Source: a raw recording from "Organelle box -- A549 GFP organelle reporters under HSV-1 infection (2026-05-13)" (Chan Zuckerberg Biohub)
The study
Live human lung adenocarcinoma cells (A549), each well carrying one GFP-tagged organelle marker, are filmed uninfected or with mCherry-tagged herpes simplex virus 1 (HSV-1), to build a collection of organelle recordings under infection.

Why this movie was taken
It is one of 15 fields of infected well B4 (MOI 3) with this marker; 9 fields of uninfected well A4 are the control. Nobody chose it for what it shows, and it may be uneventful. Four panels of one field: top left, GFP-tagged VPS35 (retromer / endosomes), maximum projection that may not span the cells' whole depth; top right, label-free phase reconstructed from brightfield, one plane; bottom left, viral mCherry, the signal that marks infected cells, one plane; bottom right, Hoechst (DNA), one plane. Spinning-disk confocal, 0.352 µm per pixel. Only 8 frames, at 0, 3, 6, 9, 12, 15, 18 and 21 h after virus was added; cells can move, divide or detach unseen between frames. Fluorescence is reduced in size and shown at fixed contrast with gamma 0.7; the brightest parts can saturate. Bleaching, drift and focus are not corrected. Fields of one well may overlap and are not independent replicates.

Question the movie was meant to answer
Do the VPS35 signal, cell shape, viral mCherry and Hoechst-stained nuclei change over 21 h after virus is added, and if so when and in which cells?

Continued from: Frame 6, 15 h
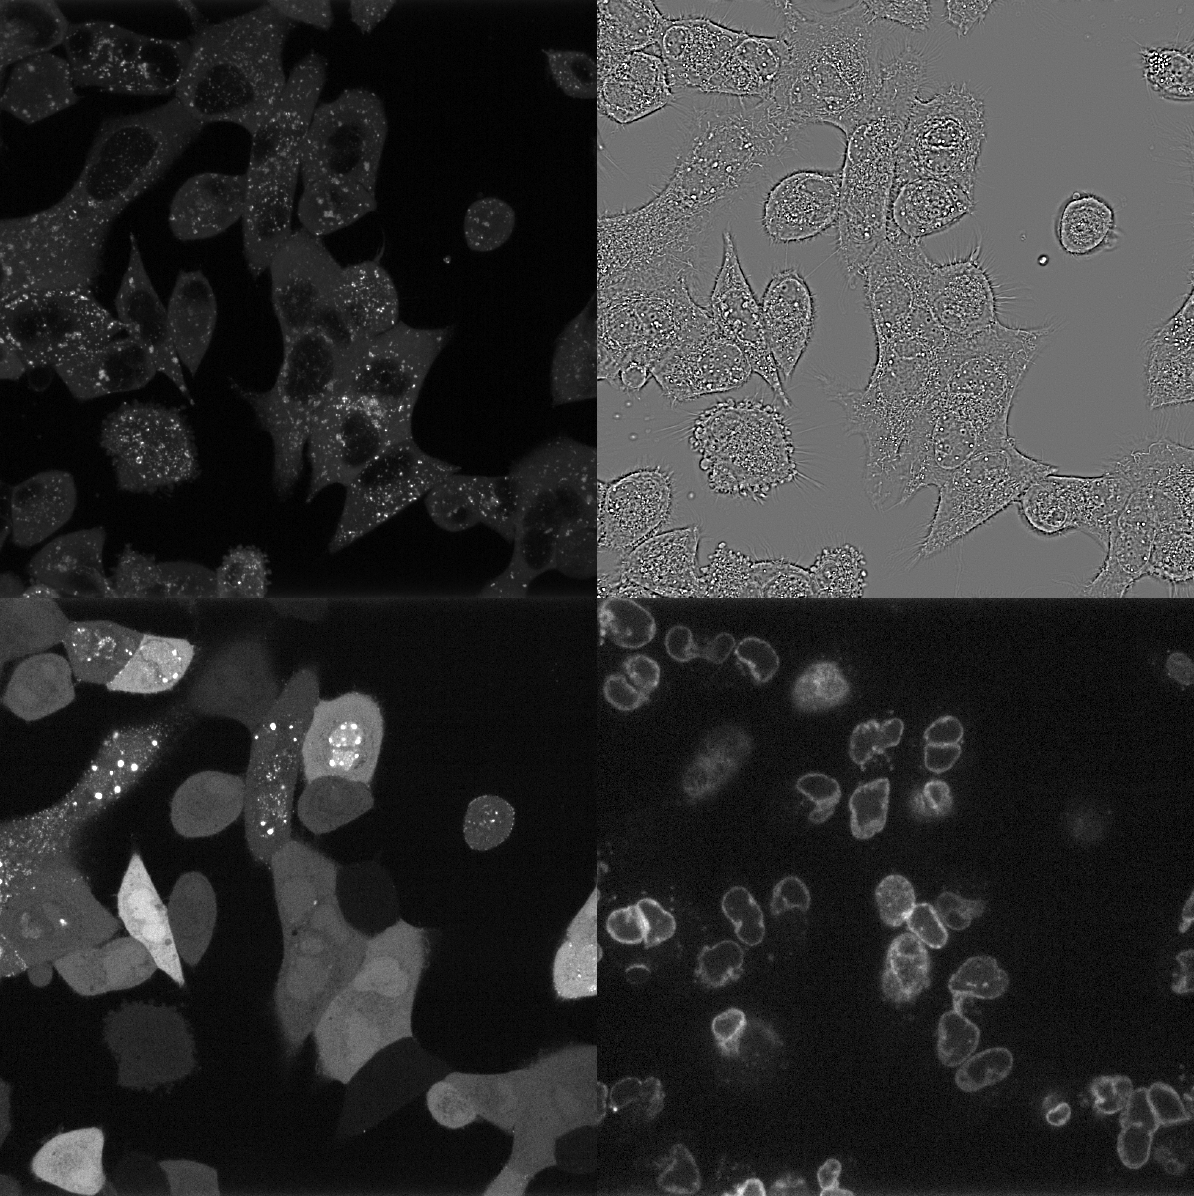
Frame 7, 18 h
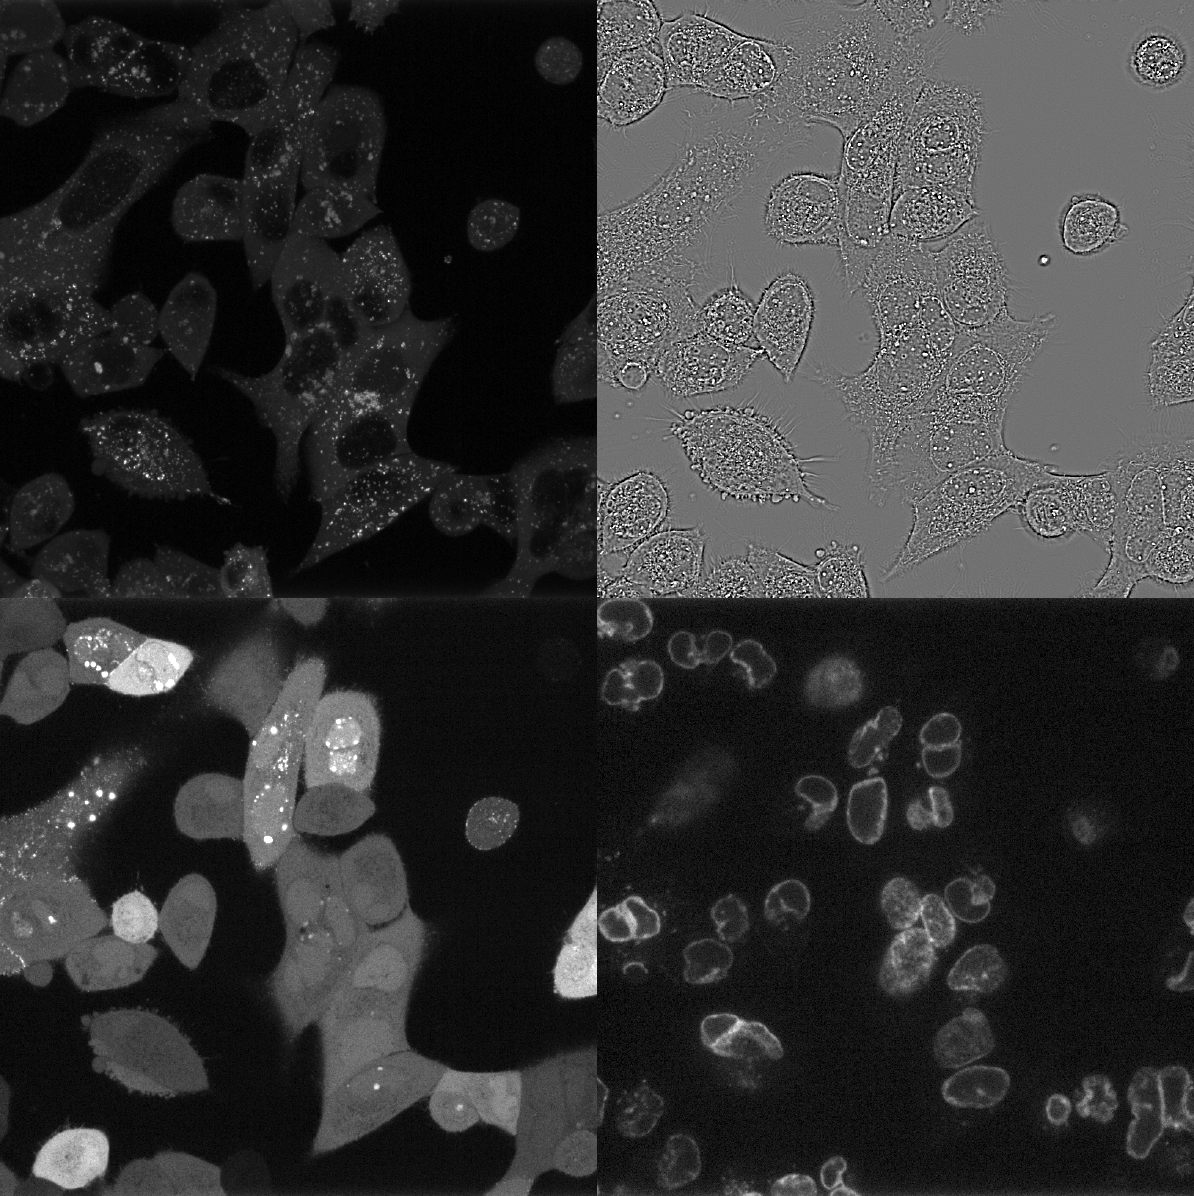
Viral mCherry is now clear in nearly every cell. The faintly positive rounded cell beside the multinucleate one respreads as its signal rises about sixfold, and the lower spread cell brightens as much and gains its first nuclear granules, so reporter expression is still catching up in late starters.

Fusion may be extending. At 15 h the multinucleate cell met its brighter neighbour at a sharp mCherry step; now the multinucleate cell has risen while the neighbour holds steady, and the step has nearly gone. Mixing could do this, but so could ordinary catching up. The newly respread cell shows why caution is needed: it nearly matches the multinucleate cell yet keeps a distinct border. At the lower right, two cells of equal brightness at 15 h are now split by a sharp step, so equal mCherry had not meant shared cytoplasm.

Cell shape changes in both directions. The bright triangular cell rounds into a ball of about half its former area with fewer VPS35 puncta, probably late detachment, while the blebbed mound elongates, so its collapse was partly reversible. A brighter mCherry wedge along the mound's flank suggests a separate cell there. The mound, lower spread cell and central group keep abundant puncta or perinuclear clusters: retromer still associates with membranes in many infected cells.

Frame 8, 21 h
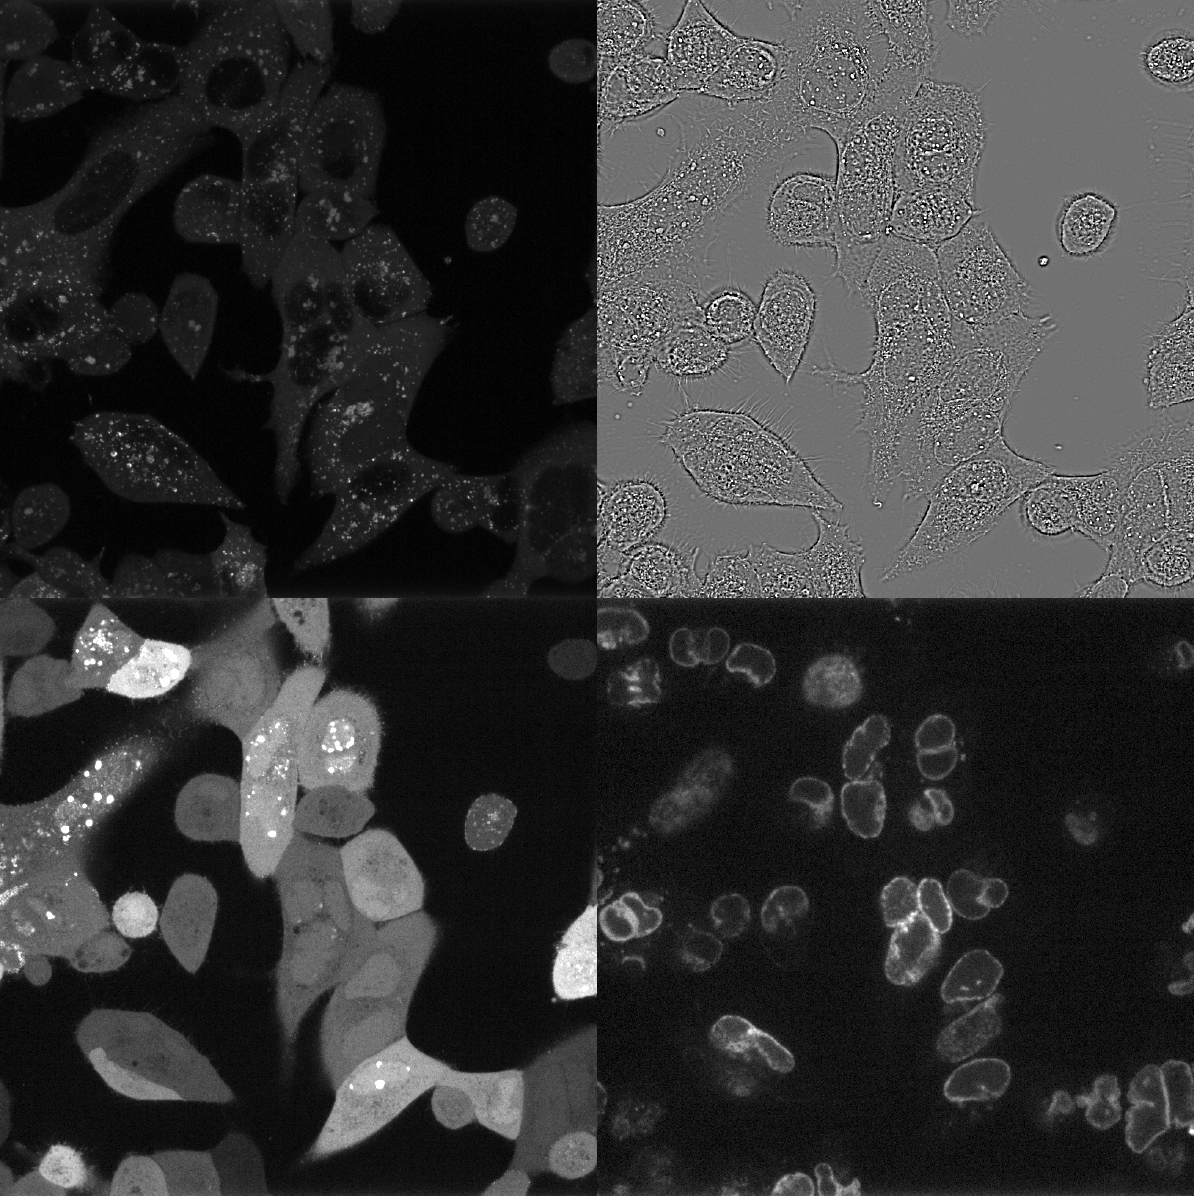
The lower spread cell may have joined its right-hand neighbour. At 18 h a sharp mCherry step crossed the bridge between them; now mCherry runs through it without a step, and the spread cell's nuclear granules have grown. That fits fusion but doesn't prove it. The spread cell overshoots its neighbour rather than settling between their earlier levels, and the upper-right central cell nearly doubles too while keeping sharp borders, so late synthesis alone can raise mCherry this fast. The same right-hand neighbour matched the large cell on its other side at 15 h, yet a sharp step separates them now. Contact alone doesn't fuse cells.

The blebbed mound has smoothed and spread further, and the mCherry step along its flank has sharpened, with a dim nucleus under the brighter wedge: the wedge is probably a separate cell beside a body holding two rimmed nuclei.

The multinucleate cell's largest nucleus now has a clearer DNA rim, while the bright lower-left cell shrinks into a ball. VPS35 remains punctate or clustered in most infected cells, so 21 h of infection brings no uniform retromer loss. Puncta are nevertheless little more than half as dense as at 0 h and the GFP signal has dropped, whereas uninfected fields keep their puncta density; the thinning therefore goes with infection rather than time or bleaching alone.

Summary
Retromer, marked by VPS35, cycles between cytosol and endosomes to sort cargo, while HSV-1 expresses its genes and replicates DNA in the nucleus. At 0–3 h the A549 cells formed a motile sheet with many VPS35 puncta and no detectable mCherry. At 6 h the first faint mCherry appeared, with DNA already pushed into a rim in the edge cell, probably by viral replication compartments. From 6 to 12 h the sheet came apart as cells retracted or rounded, and mCherry spread unevenly to most cells. By 15 h nearly every cell was at least faintly positive, and by 18 h clearly so. DNA rims became common, but not universal. From 9 h some neighbours appeared to share cytoplasm, consistent with virus-driven fusion, while others kept sharp mCherry borders. Shape change was not one-way: the blebbed lower-left mound, at least two cells, had respread by 21 h, whereas two bright cells shrank into balls. VPS35 puncta thinned to little more than half their starting density, but clusters persisted in many infected cells.

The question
Yes for all four, within three-hour steps. mCherry was faint in a few cells at 6 h, clear in a minority at 9 h, in most by 12 h and detectable in nearly all by 15 h. Strongly hollow nuclei went from none at 0–3 h to about a quarter at 9 h and half by 15 h; in three uninfected fields no more than two per field were ever that hollow. From 6 h the cells retracted, many before their own mCherry showed, while uninfected sheets spread from about two-thirds to 90–97% coverage. VPS35 puncta density fell by about 45% here, and similarly in two other infected fields, but stayed level or rose in the uninfected ones. Cytosolic GFP fell by more than half, against 20–26% in uninfected fields, so bleaching cannot explain most of it. Viral shutoff of host gene expression [PMC7925104] could contribute. Rounding alters the projection, and only one well per condition was compared, so the VPS35 mechanism remains open.

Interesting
1. DNA rims and mCherry are separable. The central paired nuclei were rimmed at 9 h with no detectable mCherry, whereas an upper spread cell was positive at 21 h with a still-filled nucleus. Nuclear remodelling may start below reporter detection, or vary between cells. Confidence is moderate, because Hoechst is one plane. Test with z-stacks and ICP8 staining, with and without a viral polymerase inhibitor.

2. Fusion may be selective. The best cases are the edge cell, whose mCherry-negative neighbour at 6 h shared its outline by 9 h, and a central pair with unequal GFP and mCherry at 9 h that was uniform by 12 h; the upper-right central cell kept a sharp border throughout. Equal brightness is weak evidence, since two lower-right cells matched at 15 h and differed sharply at 18 h. Confidence is moderate. Test with mixed cytosolic dyes, a membrane marker and gB-blocking antibody, imaged every few minutes.

3. mCherry forms nuclear granules in only some cells, from 6 h in the edge cell, and in the left spread cell they enlarged from 12 to 15 h. They could be viral assemblies or aggregates; in other work, some fluorescent tags on the capsid protein VP26 cause nuclear aggregates that often lack capsids [PMC3432071]. The enlargement is visible; the identity is not. Test by identifying the reporter, staining capsid protein and photobleaching granules.

